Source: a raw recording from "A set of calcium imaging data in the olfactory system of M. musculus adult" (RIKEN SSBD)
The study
Two-photon GCaMP imaging in living adult mice, of olfactory sensory neurons and of mitral/tufted cell dendrites in olfactory bulb glomeruli, under controlled nasal airflow and odor presentation. Across the collection, airflow rate, odor, odor dilution, and periodic versus continuous airflow are varied; each movie is one trial.

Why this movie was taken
It is a blank trial (no odor, inferred from the file name) in a concentration series, in a tracheotomized mouse. GCaMP3 reports calcium in mitral/tufted cells (dendrites in glomeruli, inferred). Artificial sniffing is about one cycle per 0.6 s (inferred). Stimulus times are not recorded; odor trials in this series start at about 55 s (inferred). Both panels show the same 509 x 24 µm strip. Top: gray fluorescence, lightly smoothed. Bottom: dF/F against the mean of 48-53 s, 4 µm blur: black no change, red +30%, yellow +80%, white +150% or more, blue -25%, cyan -50%. There are 207 frames, 0.106 s apart, each the mean of 3 scans, covering 48.0-69.8 s of a 73 s recording. Motion and bleaching are not corrected, and the detector offset is not subtracted.

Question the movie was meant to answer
Does fluorescence in the strip change during a trial without odor, and if so, when, where, and in what relation to the sniff cycle?

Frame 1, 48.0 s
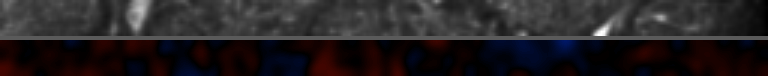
The strip crosses the input layer of a living mouse's olfactory bulb, where mitral and tufted cells probably contribute the GCaMP3 signal through their apical dendrites. In each glomerulus, sensory axons sharing one odorant receptor release glutamate onto these tufts; depolarization admits calcium and GCaMP3 brightens, while local interneurons restrain and time the response. The mottled fluorescence fits fine dendritic neuropil, and the few intense elongated profiles are probably thicker dendrites or strongly labelled cell parts. Darker gaps could be vessels or borders between glomeruli, which a strip this thin cannot settle.

Tracheotomy separates breathing from nasal airflow, so the experimenter sets the sniff. Other work shows that many sensory neurons respond to airflow pressure as well as odor, so clean air alone can drive the bulb rhythmically. This blank trial tests how much activity arises from airflow, spontaneous firing or a no-odor valve switch.

At present the dendrites appear to be near resting calcium: dF/F departs only weakly from baseline, in small patches of both signs, with no glomerulus-sized region strongly active. This frame lies inside the baseline window, so values near zero are expected. The patches could be noise, slight tissue movement or modest ongoing activity, and one frame cannot reveal sniff locking.

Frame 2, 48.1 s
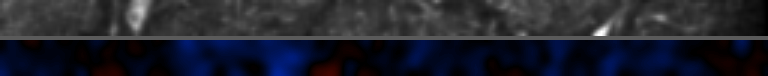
The dendrites show no clear new activity. Over this tenth of a second dF/F moves below the baseline mean across much of the strip, most strongly in a patch left of the middle, where it averages about -6%, while a few small spots stay weakly positive. The thick bright profiles keep their places and shapes, so there is no sideways shift, though a small change in focal depth would be hard to see.

The left patch's dip is about ten times the noise left after averaging over its area, so it is a real change in brightness. A fall in dendritic calcium between sniffs could produce it, as glutamate release pauses and pumps and buffers clear calcium. GCaMP3 can dim with a time constant near 150 ms from high calcium (PMC4429559), so a fall of this size in 0.1 s is quick but possible. Brain movement in depth, with pulse or breathing, is the alternative, since the dip crosses regions that probably belong to several glomeruli. The test is whether it returns about every 0.6 s, with the artificial sniff; two frames cover only a fraction of one cycle.

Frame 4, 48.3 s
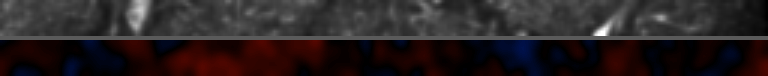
A compact group of dendrites, probably in one glomerulus, may have taken up calcium here. The neuropil between the thick bright profile and the middle of the strip, about 100 µm wide, was below baseline at 48.1 s, nearer to it at 48.2 s and weakly above it at 48.3 s. That width fits a mouse glomerulus, and a rise over 0.1-0.2 s is plausible for GCaMP3. The signal is well under +30%, so any input is modest, perhaps a puff of airflow exciting pressure-sensitive sensory neurons, or spontaneous firing.

This weakens photon noise as the explanation of the earlier dip: much of the same patch swung both ways, and because the baseline averages over several sniffs, a trough between them would read negative. The rest of the strip changes less, and a patch right of the middle dips, arguing against uniform brightening. A slight focal shift remains possible, and one rise cannot establish sniff locking.

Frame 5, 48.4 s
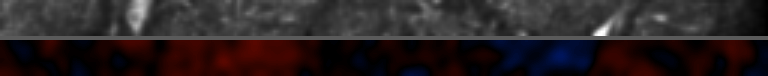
The two neighbouring territories now move in opposite directions. The dendrites in the probable glomerulus left of the middle hold their slightly raised calcium, about +7%, with the rise filling the same roughly 100 µm more evenly and ending quite abruptly on both sides. This supports a shared input to one glomerulus. Right of the middle, a patch about 50 µm wide, beside the oblique bright profile, falls further below baseline, though only to about -4%.

If that patch is a second glomerulus, its mitral and tufted cells may be in the trough of their own cycle, since other work shows that glomeruli differ in sniff phase. Inhibition by periglomerular or short-axon cells could also lower calcium, but nothing here shows it. The patch is as bright as the left territory and its fall is several times the noise of its average, so noise is a poor explanation; a small focal shift near the bright profile could still contribute. With about 0.4 s seen, less than one sniff, neither patch has yet shown a repeat.

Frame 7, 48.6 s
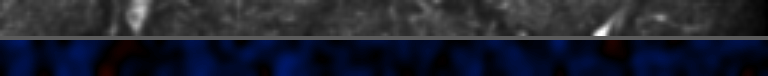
The raised calcium signal in the probable left glomerulus has gone: the rise broke into fragments within 0.1 s, and by 48.6 s its dendrites average about -5%, below baseline like nearly all the strip. The patch right of the middle sank further, to about -7% at 48.5 s, then partly recovered, so the two territories no longer oppose each other.

This low state comes about 0.5 s after the dip at 48.1 s, close to one artificial sniff. Sensory axons may be pausing glutamate release between airflow pulses while pumps clear dendritic calcium. Two dips are too few to establish locking, though.

The left territory's fall, from +7% to -5% in 0.2 s, is within reach of GCaMP3, whose decay constant is reported as about 150 ms from high calcium (PMC4429559). Its speed alone therefore does not call for movement. The bright profiles hold their position within about 0.2 µm, which leaves only a small change in depth as a movement explanation. That is still possible, because the fall also reaches regions that had shown no clear rise. The right patch turning upward while the left is still falling fits separate glomerular inputs better than one uniform shift.

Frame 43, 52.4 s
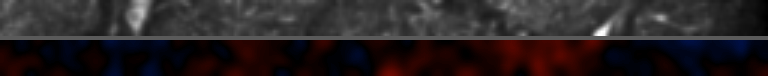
The mitral/tufted dendrites have cycled without interruption since 48.6 s, with no lasting gain or loss in the left territory. Its calcium peaks six times between 48.9 and 52.0 s, about 0.6 s apart, each swing running from roughly -8% to +7%. The far-left tuft and the neuropil beyond the oblique profile rise in nearly the same phase, while the middle territory swings less.

The patch right of the middle has its own phase. It is raised at 51.8 s, low around 52.0-52.1 s and raised again at 52.3-52.4 s, whereas the left territory peaks at 51.9-52.0 s, is low at 52.2-52.3 s and is just recovering by 52.4 s. The right patch therefore leads by about 0.15 s, a quarter of a cycle, which explains why the two oppose each other in some frames and not in others.

The spacing matches the artificial sniff, so airflow probably excites the sensory axons of these presumed glomeruli at different phases. Peak to trough takes about 0.3 s, which GCaMP3 can follow, though its slow rise probably flattens each swing. Small rhythmic movement in depth, perhaps from the mouse's own breathing, is not excluded, but one uniform movement would not give two phases with sharp glomerulus-sized borders.

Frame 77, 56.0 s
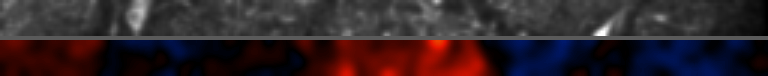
Dendrites in a middle territory, probably one glomerulus about 100 µm wide, have moved to a higher calcium state in two steps. They begin first: from about 53.6 s their sniff peaks reach roughly +10% and their troughs no longer fall below baseline, while the left territory simply keeps cycling. At 56.0 s they climb again, to an average near +14% with small spots close to +40%. The rise stops abruptly at the darker gap on the right, as expected at a glomerular border.

The far-left tuft joins later, jumping to about +13% at 55.5-55.6 s and sinking to baseline at 55.9 s before rising again. Beyond the gap, the patch beside the oblique profile does the reverse. It had been cycling to +5-7%, but from 55.7 s its dendrites stay near -5% and miss their usual lead peak.

The far-left rise and the right patch's fall come near the inferred odor time of about 55 s, so a valve switch may have altered airflow or carried residual odor. The middle territory's first step precedes that time by over a second, which suggests spontaneous activity or an earlier stimulus onset than inferred. Lateral inhibition or reduced drive could explain the low patch. Changes of opposite sign with sharp borders, while the bright profiles stay in place, make a focal shift less likely.

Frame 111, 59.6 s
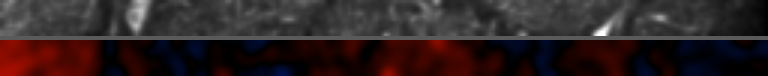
Two dendritic territories have carried strong, sniff-paced calcium since 56.0 s, and they now part company. In the middle territory the dendrites peaked near +20% on four successive sniffs from 56.2 to 58.0 s, with single spots reaching almost +70%. The peaks then shrank to about +12% at 58.6 s and +8% by 59.1 s. The far-left tuft, probably part of one glomerulus cut by the strip's edge, held its response, with peaks of about +17 to +21% on every sniff and troughs of +5 to +9%. Its signal ends sharply at the dark gap beside the thick bright profile.

This looks like a sniff-paced swing riding on a raised mean, probably because glutamate release repeats before GCaMP3 fully recovers. The middle territory's decline could come from adapting sensory input, growing local inhibition or waning spontaneous drive.

The right-of-middle patch stayed mostly below baseline, near -9% at 56.4 s and easing toward zero by 59.0 s, and the left territory's mean sank by about 3% while it kept cycling. Lateral inhibition from the active glomeruli could lower both; other work finds strong lateral inhibition only from a few surrounding glomeruli (PMC6367436). Rises in two places and falls in two others argue against uniform brightening or a single drift in depth.

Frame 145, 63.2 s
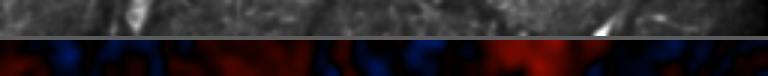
The far-left dendrites have ended a sustained response. Their calcium kept peaking on every sniff, at +16 to +25%, with the largest peak at 61.5 s. The next peak, at 62.2 s, was less than half as high, and by 62.5 s the trough was below baseline. A response of nearly 7 s that starts and stops within about a sniff, with little decline between, looks more like input switched on and off than a slow drift in depth. The middle territory had already decayed, reaching baseline by about 62 s.

The right-of-middle patch was held slightly below baseline through most of this time. After a small peak at 62.0 s it is low again at 62.6-62.8 s, passes through baseline at 62.9 s and rises abruptly at 63.0 s to about +12% by 63.1 s, while most other territories are in their trough. The left territory peaks at 62.7-62.8 s and starts rising again at 63.2 s, after the right patch, the same order as around 52 s. The left territory's mean also climbs back as the far-left response ends.

Release from lateral inhibition, or rebound after it, could explain both recoveries; a separate return of sensory drive could too. Tilting brain movement could produce opposite swings, though the adjacent oblique profile does not share the right patch's rise.

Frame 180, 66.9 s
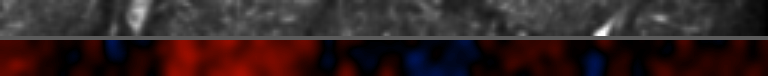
The dendrites of the left territory show the most regular swing, with calcium rising once per artificial sniff throughout. They are raised at 66.3-66.4 s, fall to about -5% by 66.6 s and climb to +13% at 66.9 s, their highest peak so far. This supports airflow-paced glutamate release, and because the troughs still pass below baseline there is no lasting calcium gain. The far-left tuft follows more weakly, with no sign of its earlier raised mean.

The right-of-middle dendrites are less regular. They peak near +9% at 63.8 s and +13% at 65.0 s but only weakly in the cycles between and after, so their drive or excitability varies from sniff to sniff. Their timing is kept: they rise first, at 66.7 s while most of the strip is low, and are fading as the left territory peaks. The lead is again 0.15-0.2 s, as near 52 s, although in a repeating cycle a lead could also be a long lag. Different airflow sensitivity or local inhibition could set the offset.

The neuropil beyond the oblique profile loses one peak near 65.7 s and sinks to about -10% at 66.1 s before resuming; the cause is not visible. Depth movement could add to such broad dips, but the staggered rises are hard to explain by uniform movement.

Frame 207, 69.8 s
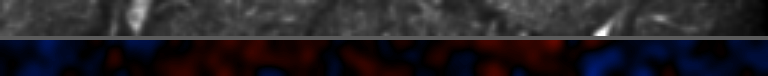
The dendrites end the trial still cycling at the sniff pace, with the same order of activation. The right-of-middle patch is raised at 69.2 s and the left territory at 69.3 s. The middle territory and far-right neuropil peak at 69.4 s, by which time the right patch is low. Nearly the whole strip falls by 69.6-69.7 s; then the right patch rises again at 69.7 s and the left territory follows at 69.8 s. The right patch's lead stays between 0.1 and 0.2 s, probably from differences in airflow sensitivity or local inhibition. Its strength still varies: it reached about +11% at 68.5 s and only +5% at 69.2 s.

The left swing is weaker than at 66.9 s, so cycle strength varies there too, perhaps with spontaneous firing. The far-left tuft and oblique profile stay mostly below baseline, which could reflect bleaching or slow drift as well as lower calcium.

Since 66.9 s the rhythm has run without another sustained response, so the far-left and middle rises that began between 53.6 and 55.5 s left no raised calcium behind. Airflow is the likely driver of the steady rhythm, because it was present before those rises and outlasts them; a small depth movement cannot be excluded.

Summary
Sensory axons converge on glomeruli, where they excite the GCaMP3-labelled dendrites, probably of mitral/tufted cells; local inhibition shapes that input. Throughout, from 48 to 69.8 s, glomerulus-sized territories showed modest calcium swings, about 5-10% either side of baseline in the left territory and smaller elsewhere. They repeated every 0.60 s, some 36 cycles in the left territory, and the right-of-middle patch led it by about 0.16 s. Airflow-sensitive sensory input is the likely driver; in other work about half of glomeruli respond to airflow without odor (PMC13116878).

On this rhythm sits one slower episode. The middle territory's mean rose from about 53.6 s, jumped at 56.0 s to sniff peaks near +20% (single spots to almost +70%), held them until 58.0 s and decayed to baseline by about 62 s. The far-left dendrites stepped up at about 55.4 s, kept peaks of roughly +15 to +25% on every sniff, and returned to baseline at 62.3-62.5 s. The right-of-middle patch went the other way, mostly below baseline from 55.7 to 62.9 s, then rose to +12% at 63.1 s with irregular strong cycles later. The left territory's mean also sank slightly during the episode.

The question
Yes, fluorescence changes; the movie answers when and where well, but the cause only partly. A sniff-paced rhythm runs from start to end, with fixed phase differences between territories. Added to it, from about 53.6 to 62.4 s, are rises in the middle and far-left territories and a fall in the right patch. The far-left response covers twelve peaks at sniff spacing. Its sharp onset and offset near the inferred odor time suggest a valve-linked airflow change, residual odor or a wrongly inferred blank; the middle territory's earlier start fits spontaneous activity or an earlier stimulus time. Sniff phase was not recorded, so locking rests on the steady period alone. The tissue moved less than 0.2 µm sideways and the phases differ between sharply bordered territories, so movement is unlikely to be the main cause, though small depth changes cannot be excluded.

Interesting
1. The far-left dendrites show little adaptation: their peak at 61.5 s is their strongest. Sensory input may be steady, or local circuits may offset its decline. I am confident of the plateau, not of its cause. Repeated blanks with clean tubing, a disconnected odor line and recorded airflow would separate residual odor from a valve effect.

2. The middle territory starts nearly 2 s before the far-left dendrites and fades while they persist. Its cells may receive adapting input, stronger inhibition or a spontaneous burst. Confidence in the timing is high, in the cause low. Presynaptic imaging and local GABA receptor block would help.

3. The right-of-middle patch is lowered while its neighbours are active and then rises above its earlier peaks. Lateral inhibition followed by rebound would fit, but so would a loss and return of its own drive. Confidence is moderate, from one episode. Activating the neighbouring glomeruli alone would test it.

4. The same patch leads the left territory by about a quarter cycle before, during and after the episode. Glomeruli may differ in airflow sensitivity or inhibitory delay. Confidence is good that the offset is stable, though a lead could be a long lag. Faster imaging, a movement-reporting red label and varied flow rate would test its origin.

